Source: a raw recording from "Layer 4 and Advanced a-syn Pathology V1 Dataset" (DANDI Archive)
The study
Alpha-synuclein preformed fibrils, which seed Lewy-like aggregates, were injected into mouse primary visual cortex (V1), and neuronal calcium was imaged there in vivo: layer 4 at 3-6 months after injection, and another mouse line at an advanced stage.

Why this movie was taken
It is one of many runs collected to follow V1 activity over the months after injection; nobody chose it for what it shows. It is a spontaneous activity run (session 3mpi-spont03) from live Scnn1a-Cre:GCaMP8s mouse 1389, 3 months after injection; fibril or control is not stated. Two-photon imaging of GCaMP8s, mainly in layer 4 excitatory neurons; it brightens when they fire and does not label aggregates. Left: fluorescence, fixed contrast. Right: same field, dF/F above each pixel's 30th percentile in this clip, 0% (black) to +130% (white); fine speckle is noise, embossed edges are tissue motion. Imaged at 10 Hz, 4 raw frames averaged per movie frame (0.4 s); 150 frames, 0-59.6 s, an excerpt (raw frames 2162-2761 of 3000). Averaging blurs fast events. Rigidly aligned, smoothed; bleaching not corrected. Scale not recorded; view may be rotated or mirrored.

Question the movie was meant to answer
What spontaneous calcium activity, if any, occurs in this field: which cells change, when, and separately or together?

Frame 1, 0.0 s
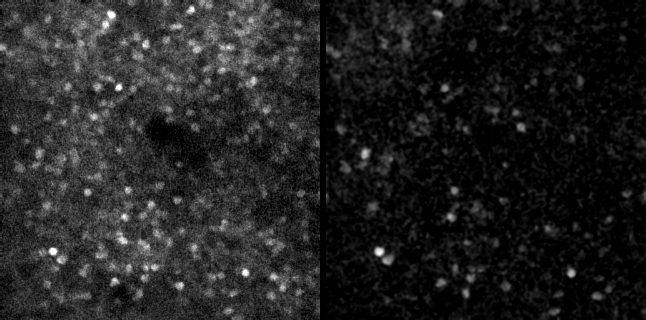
Layer 4 excitatory neurons of mouse primary visual cortex fill this field, packed as small round somata in a hazy neuropil of their own dendrites and axons plus, probably, out-of-focus cells. These neurons receive thalamic visual input and excite one another and layer 2/3, under inhibitory control from interneurons that this line should leave unlabelled. Each spike opens voltage-gated calcium channels, and GCaMP8s brightens as it binds the calcium, then dims as the calcium is cleared. Without a controlled stimulus, firing reflects ongoing thalamic and recurrent drive, which in other work varies strongly with arousal. The run asks whether these cells fire singly or together; in other work synuclein aggregates can disturb synapses and excitability, but this animal's treatment is not stated.

At the start the network is sparsely active. A minority of somata sit above their own baselines, most strongly a neighbouring pair in the lower left, with others scattered across the field, while most cells are near baseline. Neuropil in the upper left is faintly raised, perhaps from shared input. Many somata that are bright in raw fluorescence show little dF/F, so they probably differ in expression or resting calcium. The dark, cell-free patch near the centre is probably a blood vessel, which excludes the indicator.

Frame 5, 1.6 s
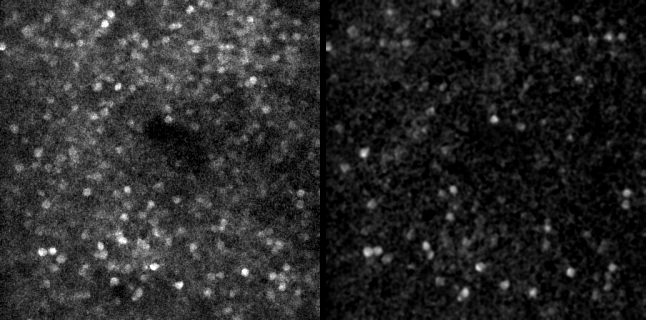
The network stays sparsely active, but different cells take over, with onsets staggered rather than shared. Of the lower-left pair, the brighter soma holds for about 0.4 s and then dims as calcium is cleared faster than new spikes admit it, and its partner fades too. A third soma touching the brighter one switches on by 1.2 s. Further along the lower field, one neuron jumps within a single frame at 0.8 s and then decays, while another climbs until 1.6 s. A cell beside the presumed vessel and two adjacent cells at the right edge are also up by then.

Abrupt rises with slower falls fit brief bursts of spikes. The left-side soma that stays raised throughout probably keeps firing, since GCaMP8s decays within a fraction of a second after single spikes in other work. Close neighbours sometimes rise near one another in time, perhaps through shared input or signal spillover. In the last frame the background steps up by about 6% across the whole field. This could be a weak common input to the neuropil or a change of focus, but the somata do not fire together with it.

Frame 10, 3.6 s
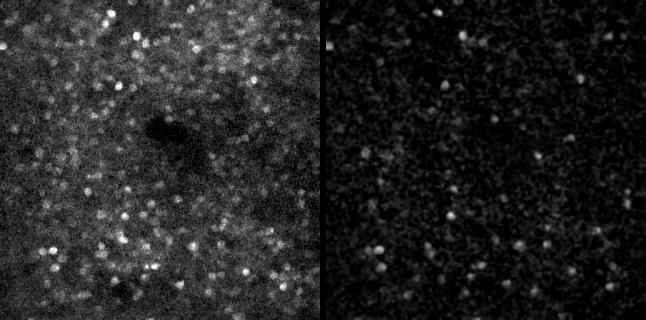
Activity keeps passing from cell to cell rather than recruiting the layer 4 population together. The left-side soma that had stayed raised holds until about 2.4 s, then falls to about half its earlier level by 3.2 s without reaching baseline, so its firing probably slowed and calcium clearance took over. The neuron beside the presumed vessel also fades, as does a bright lower-field cell after 2.4 s.

Others start at separate times. A neuron at the upper right builds from 2.0 s to a peak near 2.8 s, when one in the upper field and one on the far side of the vessel also become active. A soma just below the touching lower-left pair switches on at 3.2 s, while within the pair the initially brighter cell fades and its partner stays up. Two more, above and below the vessel's level, brighten at 3.6 s.

Touching neighbours thus diverge, so spillover alone cannot explain their signals. Staggered turnover suggests weakly correlated drive, though 0.4 s averaging could hide finer synchrony.

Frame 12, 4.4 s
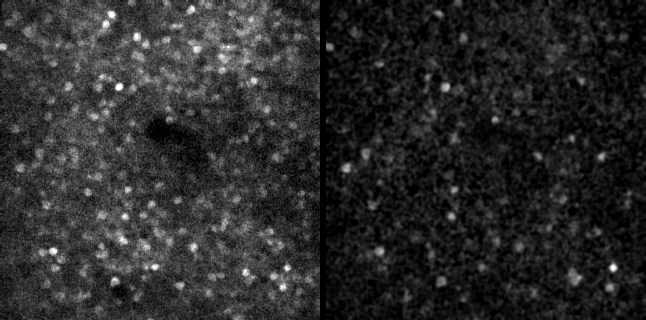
The layer 4 network now shows a weak shared rise on top of the cell-to-cell turnover. By 4.4 s the neuropil is slightly above baseline across much of the field, especially the upper part and around the presumed vessel, whose interior stays dark. This probably reflects many axons and dendrites, plus out-of-focus cells, taking in a little calcium together, as common thalamic or recurrent drive would produce. A slight shift of the tissue, perhaps with a change in focus, could contribute, so one frame is weak evidence for a population event.

Single somata remain sparse. A neuron near the lower right switches on at 4.0 s and is the strongest by 4.4 s, when others at the left edge, the right side and beside the lower dark patch join it. A neuron above and left of the vessel more than doubles its signal at 4.0 s and holds it, probably through a burst that continues. Meanwhile, the upper-field cells and the soma below the touching lower-left pair fade. The shared input, if real, is therefore not driving all cells strongly.

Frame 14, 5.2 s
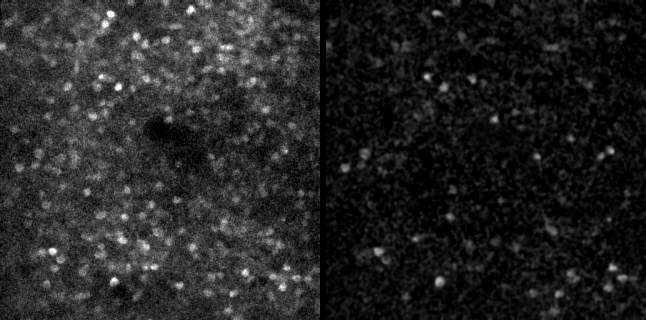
The weak shared signal subsides within 0.8 s, while individual layer 4 neurons carry on firing. The neuropil is still raised across the field at 4.8 s, only a little less than at 4.4 s, and by 5.2 s has sunk back to the level it held before the rise. A brief common input that has ended would do this as calcium is cleared, but several somata look smeared sideways at 5.2 s, so tissue movement or a focus change remains as likely.

Somata follow their own courses. The lower-right neuron that was strongest fades by 5.2 s, probably because its burst ended. A cell near the neuron above and left of the vessel rises at 4.8 s, and a third joins by 5.2 s; the dark gap between the first two could be partly motion. At the right side, one soma fades as its neighbour brightens, again arguing against simple spillover. The cell beside the lower dark patch strengthens and holds, while the one at the vessel's edge stays raised, both probably through repeated spiking.

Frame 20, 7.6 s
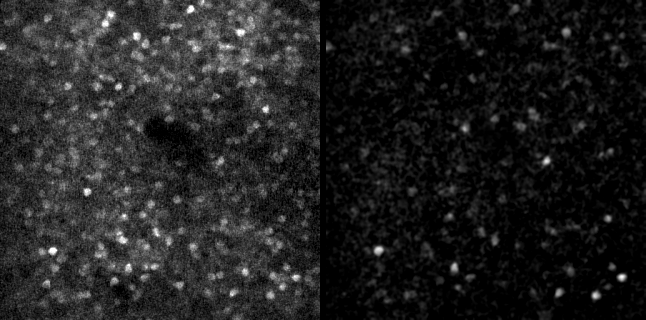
One layer 4 neuron now sustains strong activity for about 2 s while others keep turning over. This cell, near the right edge of the lower field, brightens sharply by 5.6 s and is still high at 7.6 s. Another low in the field rises with it but sinks to little more than half its peak by 7.6 s, and a soma lying between them joins at 6.8 s. The long plateau probably needs repeated spiking, since calcium would otherwise be cleared.

To the right of the vessel, one neuron fades as its close neighbour climbs from about 5.6 s to a peak near 7 s, a gradual rise that suggests spikes adding up rather than a single burst. The cell beside the lower dark patch declines by 6.4 s, before a different soma just above it brightens, strongly by 7.2 s. The group above and left of the vessel also fades, while an upper-right neuron starts at 6.4 s.

Neuropil is faintly raised across the field at 6.4-7.2 s, most toward the upper right, and drops again by 7.6 s, perhaps from weak common input or a focus shift. Most somata do not follow it.

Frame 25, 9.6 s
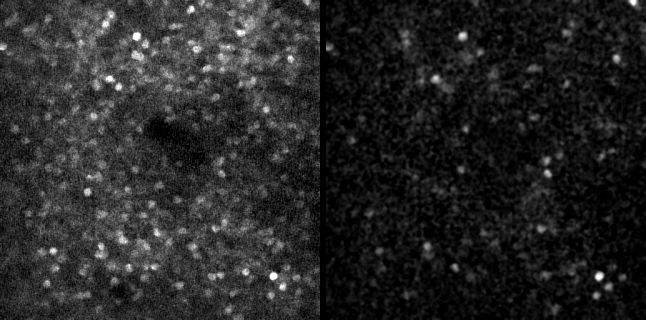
The long plateaus end and a new, mostly upper and right-sided set of layer 4 neurons takes over, again cell by cell. In the lower field, the left-hand soma fades gradually from 7.6 s to less than half its level by 9.2 s, the strong right-edge cell does the same by 9.6 s, and its lower neighbour declines more slowly. Such gradual falls suggest that firing tapers off, since one burst followed by clearance alone should end sooner.

Close to those declining cells, a different soma brightens at 8.8 s and is the strongest of that cluster by 9.2 s, with a touching neighbour weaker beside it. In the upper field, one neuron climbs from 8.4 s and holds from 9.2 s, while another below and left of it builds from 8.8 to 9.6 s. Right of the vessel, the earlier active cell dims as the soma just below it switches on at 9.2 s.

Behind them the neuropil brightens by about 7% across the field between 8.4 and 9.6 s. Rising common input could do this, but a focus change could too.

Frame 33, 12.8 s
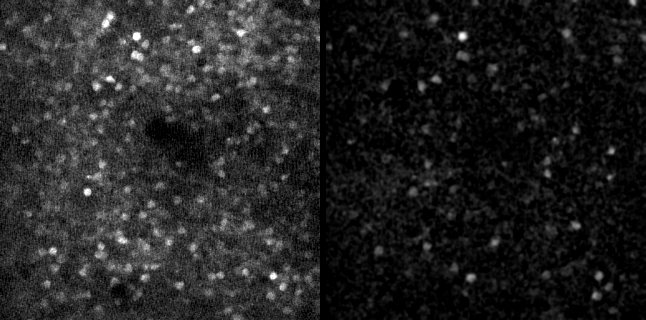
One upper-field layer 4 neuron now holds its activity throughout, so with its earlier plateau it has stayed high for over 3 s, probably through sustained spiking. Around it, the neuropil brightens weakly across the whole field, peaking at 10.4 s about 10% above its level at 8 s and subsiding over the next second or so. Weak common input or a focus change could produce this; few somata switch on with it.

Other cells keep turning over. The newer lower-right soma stays strong until 11.2 s and then declines, while a lower-field neuron, weak at 11.6 s, rises sharply by 12.4 s and is already falling at 12.8 s, as a short burst would produce. Right of the vessel, the lower soma of the active pair dims by 10.8 s and partly recovers at 12.4 s, so it probably fired again.

Between these cells, an elongated signal spreads sideways from an active soma from 10.0 s and fades by 12.4 s. It is probably a neurite lying in the plane or several small adjacent sources; its confinement argues against movement alone. Left of the vessel a patch of neuropil outlasts the general rise, to about 11.6 s, perhaps from local input.

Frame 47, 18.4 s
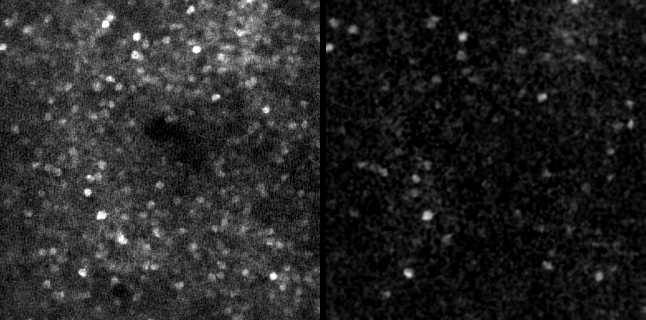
The layer 4 network keeps handing activity from cell to cell, now with very different durations. The upper-field neuron stays high until at least 16.4 s, then is dimmer at 17.6-18.4 s. Raised for about 9 s in all, it has probably been firing repeatedly and is now slowing. Others are briefer: a lower-field cell right of centre is bright at 14.8-15.6 s and falls by 16.4 s, while a lower-left one jumps at 15.6 s, holds for about 0.8 s and then drops.

A neuron above and right of the vessel is strongly active by 15.6 s and fades slowly. At the upper left, an edge cell peaks around 15.6-16.4 s as another nearby rises later. A lower-left soma climbs gradually from 15.6 to 18.4 s, suggesting accumulating spikes, whereas one below it jumps only by 18.4 s, more like a burst. Upper-right neuropil is faintly raised at the end, perhaps from local input, but cells still do not rise together.

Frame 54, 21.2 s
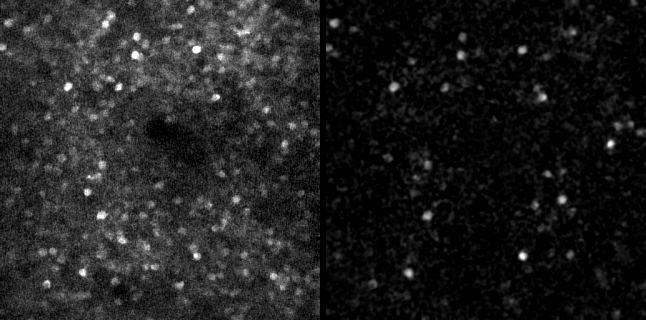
Layer 4 activity shifts toward the right side and upper field, where several neurons switch on over about 2 s, a loose clustering rather than a synchronous event. One soma right of and below the vessel is up by 19.6 s and peaks at 20.4-20.8 s with weaker neighbours. A right-side cell builds from 19.2 s and is strong at 20.4 s, and a lower-field neuron rises later, to 21.2 s. Partly shared local input could bias these cells to fire, though chance overlap is also possible. An upper-left neuron also starts abruptly at 20.4 s, so the onsets are not confined to one side.

In the upper field, a neuron right of the close pair switches on at about 18.8 s, is strong by 19.6 s and stays raised. Within the pair, one member dims as the other climbs to a peak near 19.6-20.4 s, again showing separate drive. The neuron above and right of the vessel and the lower-left burster both dip around 20.0 s and then recover, so they probably fired again. The slowly rising lower-left soma stays raised. The faint upper-right neuropil signal subsides without population recruitment.

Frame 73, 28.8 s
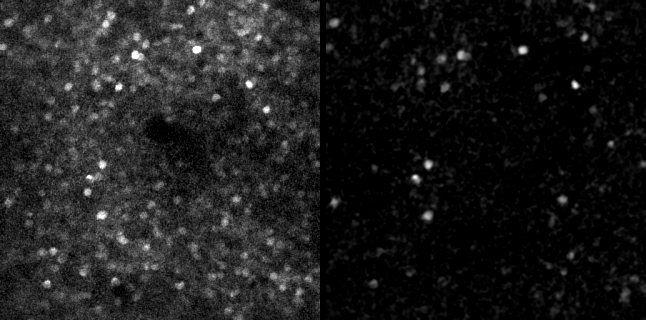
Layer 4 keeps a small core of neurons active for many seconds while shorter-lived cells turn over around it. One upper-field soma strengthens by 22.4 s and stays high to 28.8 s, and the neuron to its left is also still raised; both probably spike repeatedly, since calcium would otherwise clear. Left of and below the vessel, a soma that was faint at 21.2 s is strong by 22.4 s, then weakens by 27.6 s. It is brighter again by 28.4 s, just after its close neighbour becomes strong at 28.0 s, perhaps through shared local input.

The right-sided cluster breaks up: its lower-field cell fades by 23.6 s, as a neighbour below it peaks near 22.4 s and then declines. The strong right-side cell falls to less than half its peak by 23.6 s but returns by 26.4 s, suggesting a second burst. At the upper right, another neuron strengthens to a peak near 27.2 s, and by 28.8 s one above and right of the vessel has risen sharply. Faint, diffuse neuropil signal at 22.4-24.8 s subsides by 26.4 s without recruiting the somata together; a focus change could contribute.

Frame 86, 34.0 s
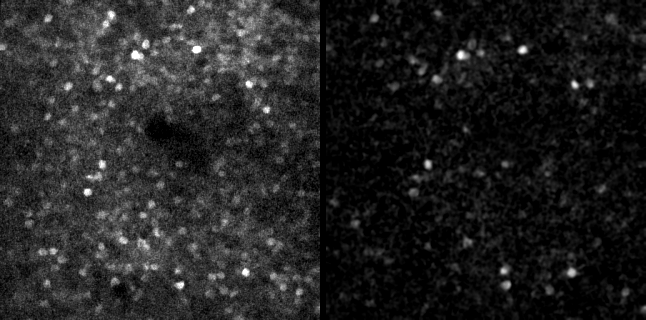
The layer 4 network keeps its persistent core firing while most of the neurons active around it are replaced. The two upper-field cells dim by 30.4-30.8 s, then rebound together: both step up at 31.2 s, the right one straight to full strength and the left one a frame later. Both hold to 34.0 s, so renewed spiking is likely. Two right-side neurons and one in the lower field switch on in the same 0.4 s frame, so brief common drive is possible, though most cells stay quiet. The neuron above and right of the vessel stays raised throughout, and its neighbour has joined by 34.0 s.

Left of and below the vessel, the close pair separates: one cell falls to near baseline by 30.4 s while the other dims and recovers, which weakens the idea of shared input. The stronger of the right-side somata fades again within about 2 s.

In the lower field, two adjacent somata build from 32.4 s, probably through accumulating spikes, and one to their right rises sharply by 34.0 s. Faint late neuropil signal brings no population event.

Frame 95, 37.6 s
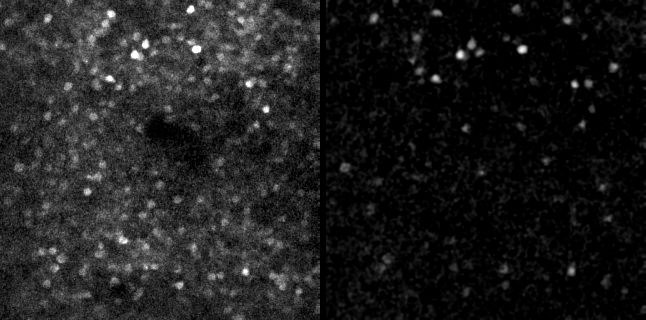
Layer 4 activity now concentrates in the upper field, above the presumed vessel, as neurons elsewhere fall quiet. Both persistent upper-field cells stay high throughout, so they probably keep spiking. A smaller neighbour touching the left one rises from 34.4 s to a peak near 36.4 s, later than its partner, which fits separate drive.

Neuropil brightens most across the upper field at 34.4-35.2 s, as two top-edge somata, an upper-left soma, the small touching neighbour and the right member of the pair above and right of the vessel all strengthen. So many overlapping rises in one region suggest shared regional input, though a focus change could contribute. The haze fades by 36.0-36.8 s, but several somata outlast it. The upper-left soma dims by 37.6 s while its close neighbour brightens from 36.8 s, so handover continues within the active region.

Below the vessel, the close left-hand pair fades away by 36.0-36.4 s. Of the two adjacent lower-field somata, one is gone by 35.6 s while the other dips at 34.8-35.2 s, recovers briefly and fades by 37.2 s. The lower-right cell weakens but remains active.

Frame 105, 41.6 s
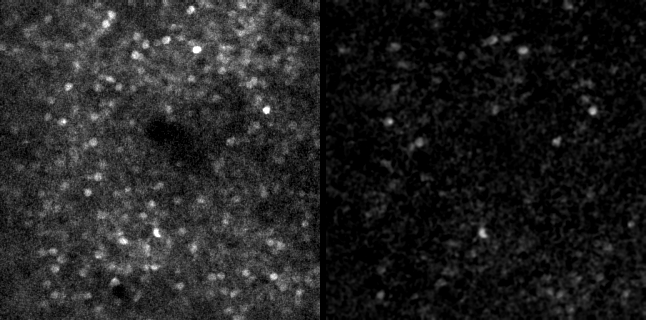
The upper-field cluster breaks up as its neurons quieten, and layer 4 activity scatters again to cells beside and below the presumed vessel. The two persistent upper-field cells now part ways: the left one dims steadily from 37.6 s to near baseline by 40.8 s, while the right one weakens but remains active. A decline over about 3 s is slower than calcium clearance alone should take, so firing probably tapered off. The left cell's touching neighbours, the upper-left soma and the pair above and right of the vessel also fade, over slightly different times.

Between 39.6 and 40.4 s, three widely separated somata switch on: one left of the vessel, one in the lower field and one near the lower-right edge. The lower-right cell soon fades, while the lower-field cell peaks at 40.8 s and the left one dips, then partly recovers. Brief common drive could time these onsets, but most cells stay quiet and chance is possible. Others near the vessel's level build more slowly to 41.6 s.

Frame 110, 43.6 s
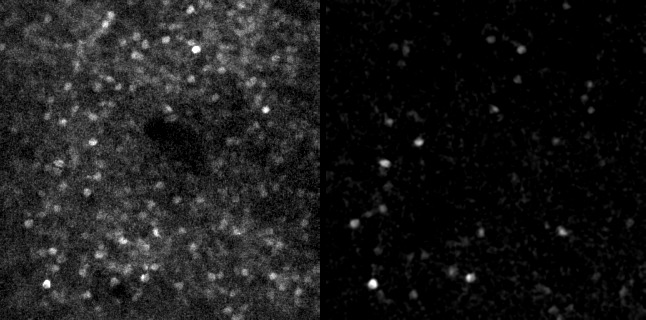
Activity shifts to the left and lower field, where several layer 4 neurons switch on in close succession. A soma at the left turns on at 42.8 s and strengthens. By 43.2 s a left-edge neuron and one near the lower-left corner are clearly up, the latter becoming the strongest cell by 43.6 s. A lower-field neuron rises over the same two frames, and one at the lower right is clear by 43.6 s. Onsets spread over about 0.8 s could reflect partly shared drive, but most neighbours stay quiet and chance overlap remains possible.

The soma left of the vessel stays raised throughout, probably by repeated spiking, whereas the lower-field cell that peaked at 40.8 s declines gradually, so its firing is probably tapering off. A different lower-left cell is weakly up at 42.0-42.4 s. Behind them, fluorescence sinks by about 8% across the whole field between 41.6 and 43.6 s. Neuropil input may be easing, but a change of focus or of light would look the same, and it accounts for some of the dimming of the persistent upper-field neuron. A faint strand beside the left-edge soma at 43.2-43.6 s may be an active neurite.

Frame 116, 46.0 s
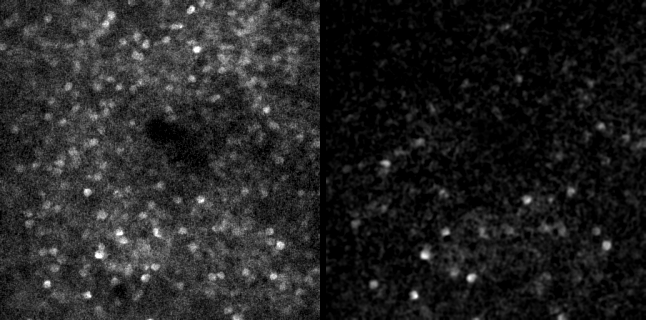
Fluorescence across the whole field reaches its lowest point and then recovers, while a few layer 4 neurons keep firing through the dip. By 44.4 s the field is about 10% below its usual level, bright somata and dim neuropil falling in nearly the same proportion, and by 46.0 s it is slightly above. A withdrawal and return of input to the whole neuropil could do this, but so uniform a change also fits a shift of focus or of light through the tissue. Apart from the dip, few somata are active: the left-side neuron strengthens to a peak near 44.8-45.2 s, while the one near the lower-left corner stays strong until 44.4 s and then declines over more than a second, as tapering firing would produce.

From 45.2 s a lower-left soma switches on and strengthens to 46.0 s. One near the bottom edge and another at the lower right build over the same frames, while the already active lower-field cell peaks again, probably through renewed spiking. Several cells below and right of the vessel are faint at 45.6 s, and one is clearly up by 46.0 s. The recovering neuropil overshoots most in the lower field, and more somata rise in this one frame than in any other so far. Together these suggest partly shared drive there, although most somata still do not fire strongly.

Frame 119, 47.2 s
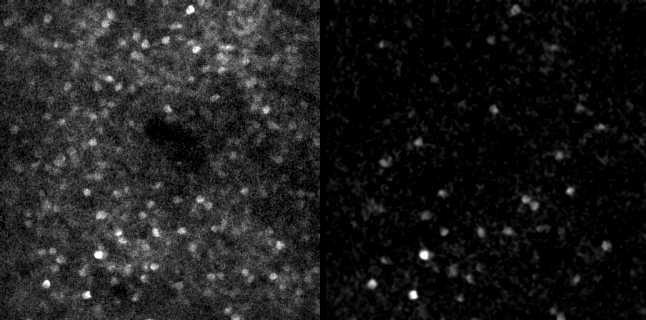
The shared lower-field signal subsides, leaving individual layer 4 neurons active within it. The neuropil haze is weaker by 46.4 s and nearly gone by 47.2 s, as a brief common input would leave once calcium cleared, though a focus change still fits. Several somata outlast it: the strong lower-left cell stays high and two others toward the lower-left corner strengthen, so these cells probably keep spiking.

The soma that had peaked again near the bottom of the field instead fades sharply by 46.8 s, its burst probably over, and the right-edge cell weakens by 47.2 s. Below and right of the vessel, one neuron dims gradually as its touching neighbour rises from 46.4 s to match it, while another to their right peaks at 46.8 s. Of the row of faint cells beneath them, the left two persist and the right ones fade. By 47.2 s a soma at the vessel's upper edge and one at the top of the field have also become active, so firing is scattering again.

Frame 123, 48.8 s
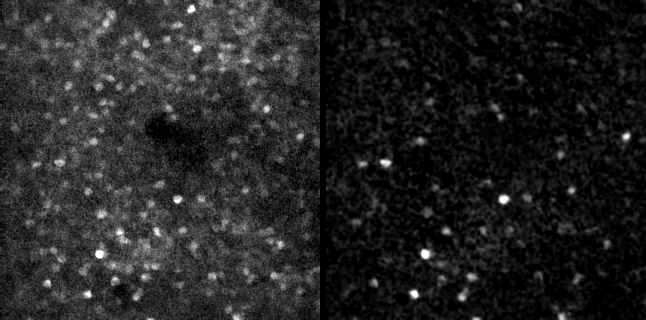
Layer 4 keeps a few lower-left neurons firing while new cells join, three of them in the same 0.4 s frame. The strong lower-left soma and one near the bottom edge stay high throughout, probably through repeated spiking, while the neuron toward the lower-left corner declines gradually. A soma just above the strong cell rises by 47.6-48.0 s and has faded by 48.8 s. The touching pair below and right of the vessel also fades.

At the left side, a soma that dimmed after 47.2 s brightens slightly at 48.4 s with a close neighbour. At 48.8 s it more than doubles, a neuron below the vessel jumps from near baseline to one of the strongest signals, and one at the right edge triples, as bursts would produce. These three lie far apart, and the background rises by about 6% across the field in the same frame. Brief common drive is therefore plausible, although only a few cells take part, most somata stay quiet and a focus change could contribute to the background.

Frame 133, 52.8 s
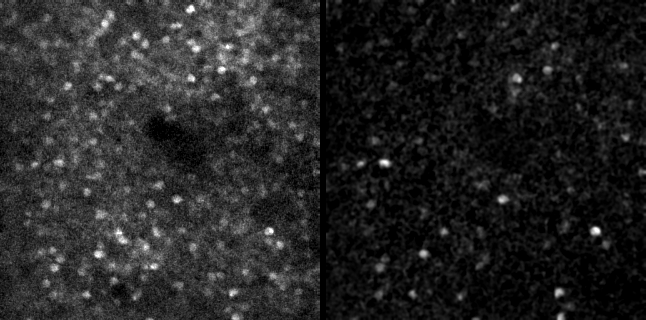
The lower-left group winds down and layer 4 activity spreads to the right and upper field, again mostly one cell at a time. The strong lower-left soma stays high until 52.0 s, then is dimmer at 52.8 s, so after about 7 s its repeated firing has probably slowed. The one near the bottom edge starts to fall from 51.2 s and drops further, to less than half. Briefer events pass around them: a nearby soma peaks at 49.2-49.6 s and declines over about 1 s, while another farther left is strong by 50.8 s and has lost more than half by 52.8 s.

The close left-side pair trades places. Its right member dims by 50.0 s, the left peaks near 51.6-52.0 s, then the right rebounds at 52.4 s, which argues for separate drive between neighbours. The neuron below the vessel, which lies much farther from that right member, also decays and then rebounds in the same frame. These two had also switched on together at 48.8 s, so they may share an input, though two coincidences could be chance.

A lower-right neuron, faint at 51.6 s, is strong from 52.0 s; by 52.8 s, one near the bottom edge and several upper-field cells have joined. Neuropil across the field is faintly raised from 51.2 s, without recruiting the somata together.

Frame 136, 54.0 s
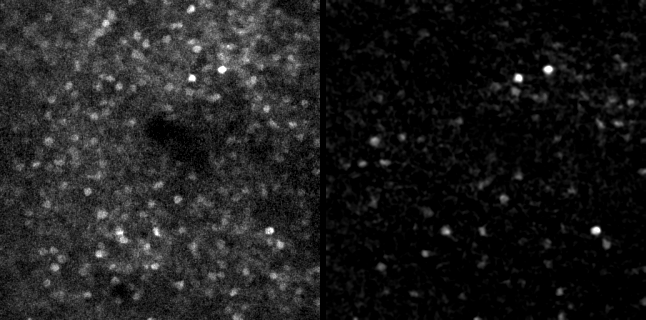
Strong firing in layer 4 contracts to three neurons, as two upper-field cells become fully active and most of the lower-field set winds down. The left upper cell is strong by 53.2 s, while the right one climbs to match it by 53.6 s. Both then hold, probably through repeated spiking. They are not the pair that stayed active in the upper field earlier: they sit below and to the right of it, and the earlier two are quiet now. The same region thus hosts long activity in different cells at different times. Their overlapping rise allows partly shared drive, but the soma touching the left cell stays weak, so its neighbours are not equally recruited.

The lower-right neuron remains strong throughout. By contrast, the right member of the left-side pair, the neuron below the vessel and the one near the bottom edge fade over about 1 s, their bursts probably over. A soma just above the left-side pair and one in the lower field are clearer by 54.0 s. A few right-side somata rise weakly from 53.2 s amid faint neuropil signal, without wider recruitment.

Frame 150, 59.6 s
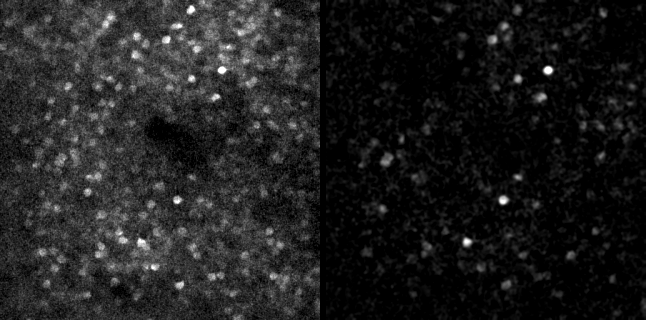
The two upper-field neurons part as layer 4 activity passes to other cells. Both stay strong to 56.8 s, then the left one dims to about 60% of its level by 58.0 s and holds there, probably firing more slowly. The right one dips at 57.6 s but is at full strength again by 58.0 s, so it probably resumed spiking. A soma below them, weak at 54.8 s, strengthens by 57.6 s and then weakens, while a top-field cell peaks at 57.6 s and its neighbour is clearer at 59.6 s.

A neuron right of the vessel is active from 54.8 to 57.6 s, and the lower-right one falls near baseline by 59.6 s. Below the vessel, the soma that fired at 48.8 and 52.4 s climbs again from 58.8 s, alongside a lower-field cell that had been quiet; both are strong by 59.6 s. Their parallel rises could reflect shared input.

Across this minute, spontaneous activity stays sparse and mostly staggered. Some cells re-enter active periods, the background brightens and dims weakly across the whole field, and no field-wide somatic event appears. Without the treatment or a control, none of this can be tied to synuclein pathology.

